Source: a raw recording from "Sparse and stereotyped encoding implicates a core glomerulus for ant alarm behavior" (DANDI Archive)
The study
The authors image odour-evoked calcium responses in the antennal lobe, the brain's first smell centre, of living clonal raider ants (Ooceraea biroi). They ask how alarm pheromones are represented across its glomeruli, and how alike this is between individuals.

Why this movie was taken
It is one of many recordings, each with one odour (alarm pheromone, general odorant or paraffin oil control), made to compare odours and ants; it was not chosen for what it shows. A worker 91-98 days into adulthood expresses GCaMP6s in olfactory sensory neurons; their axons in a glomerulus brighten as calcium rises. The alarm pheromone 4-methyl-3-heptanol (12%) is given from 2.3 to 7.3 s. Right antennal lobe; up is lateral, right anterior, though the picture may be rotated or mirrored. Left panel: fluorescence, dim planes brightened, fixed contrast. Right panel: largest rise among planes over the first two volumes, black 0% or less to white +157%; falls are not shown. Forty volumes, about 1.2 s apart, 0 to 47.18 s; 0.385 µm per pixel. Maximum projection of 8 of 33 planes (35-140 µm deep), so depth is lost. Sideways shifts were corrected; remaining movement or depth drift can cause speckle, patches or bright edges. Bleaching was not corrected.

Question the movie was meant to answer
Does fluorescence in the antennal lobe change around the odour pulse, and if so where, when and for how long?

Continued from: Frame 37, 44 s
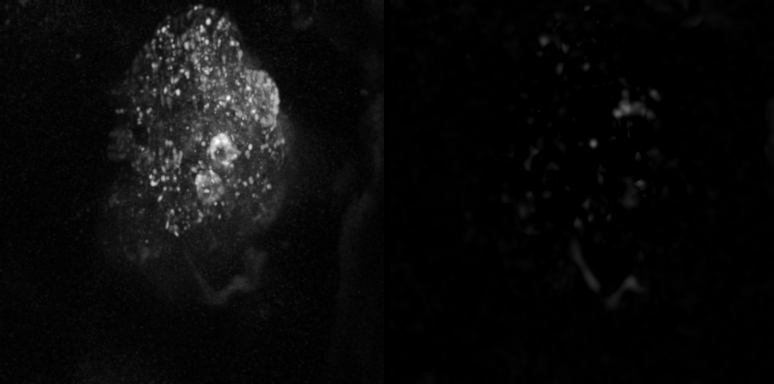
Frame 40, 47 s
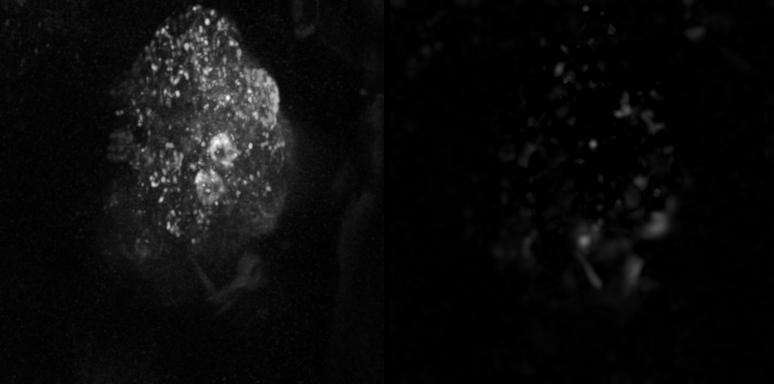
The end of the antennal lobe nearest the strand shifts once more as the recording closes, about 40 s after the odour ended, and its sensory axons show no secure late response. The strand's V breaks into separate arms at 45 s, and a rounded patch appears at the lobe's end beside one arm, becoming compact and stronger by 47 s. A second patch, on the nearby margin at the oval's site, emerges at 46 s and grows, with raw fluorescence brighter there too.

Spontaneous firing could raise calcium in a few terminals this gradually, but diffuse rises around the strand and spreading speckle favour tissue entering from another depth. The brightest glomerulus and its neighbour keep their structure, though the brightest one is clearly dimmer than at the start.

The oval's site has now lit repeatedly without odour, so the oval is a poor candidate response. The crescent does not come back with these patches, and the inner marginal compartment stays near baseline. Those two sites, bright for many seconds after the odour and then fading, remain the best candidates, with the crescent the stronger.

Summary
Olfactory sensory axons converge on glomeruli, so an odour should brighten specific compartments as calcium enters their terminals and GCaMP6s reports it. During most of the pulse (2.3-7.3 s) the lobe showed only scattered speckle and patches that followed tissue movement. At 7-8 s a compartment on the lobe's margin brightened, and at 10 s a stronger crescent, about 6 by 11 µm, appeared on the dimmer bright glomerulus's side facing the brightest one. The crescent held its place and most of its strength to about 21 s, weakened unevenly from 22 to 36 s and was almost gone by 38 s. The inner marginal compartment faded more gradually. The brain moved throughout: the whole lobe was displaced at 18 s and 23 s, each time largely recoiling within about one volume, and its end near the outside strand shifted repeatedly until 47 s.

Volumes in which the lobe sits almost identically separate time from position. The crescent is absent at 7 s but strong at 12 s, and strong at 16 s but only a faint trace at 39 s. The oval beside the inner compartment behaves differently: it lit at 5 s and again at 22, 34, 41 and 47 s, so tissue position made much of it.

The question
Probably yes, at a few sites. The best candidate is the crescent: onset between 8.5 and 9.7 s, a peak rise of about 80-90%, and a duration of some 15-25 s. The inner marginal compartment, rising from about 7 s, is second; a diffuse patch toward the opposite end, from 11 to 16 s, is weaker. The late start is not odd: in other ants given this odour or a related alarm alcohol, the clearest compartments also first brighten at about 7-8 s and decay over many seconds, which suggests slow odour arrival and slow clearance. A sparse response also agrees with other work on this ant, where only a small fraction of about 500 glomeruli respond to alarm pheromones [PMC11265976].

This is not proof. The crescent first appeared in a volume that had also shifted, it fills neither bright glomerulus in the flattened picture, and a beaded cluster at 39-44 s persisted about as well without odour. A second recording of the same odour in this ant changes too broadly to confirm the sites, and there is no oil control here. A broad, strong response is not supported.

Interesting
1. The crescent may be a small glomerulus hidden above or below the dimmer bright one, or active axons in part of that glomerulus. I favour calcium over movement, moderately. Separate planes, repeated odour and oil trials, and a calcium-insensitive marker would separate these.

2. The brain jumped at 18 s and 23 s and sprang back quickly. Muscle contraction or haemolymph pumping could do this. I am confident of displacement, not of its source. Faster imaging with a reference fluorophore, alongside video of the ant's body, would test it.

3. The brightest glomerulus ends about 30% dimmer than it began, against about 15% for its neighbour and 10% for the lobe, and much of the early loss is gradual. The brightest pixels are clipped at the start, so the true fall may be larger. Whole-lobe bleaching alone does not explain the difference; depth drift, faster local bleaching, or falling calcium after high resting activity or inhibition could. The change map hides falls. Odour-free and oil recordings, measuring the full glomerulus against a reference fluorophore, would distinguish them.

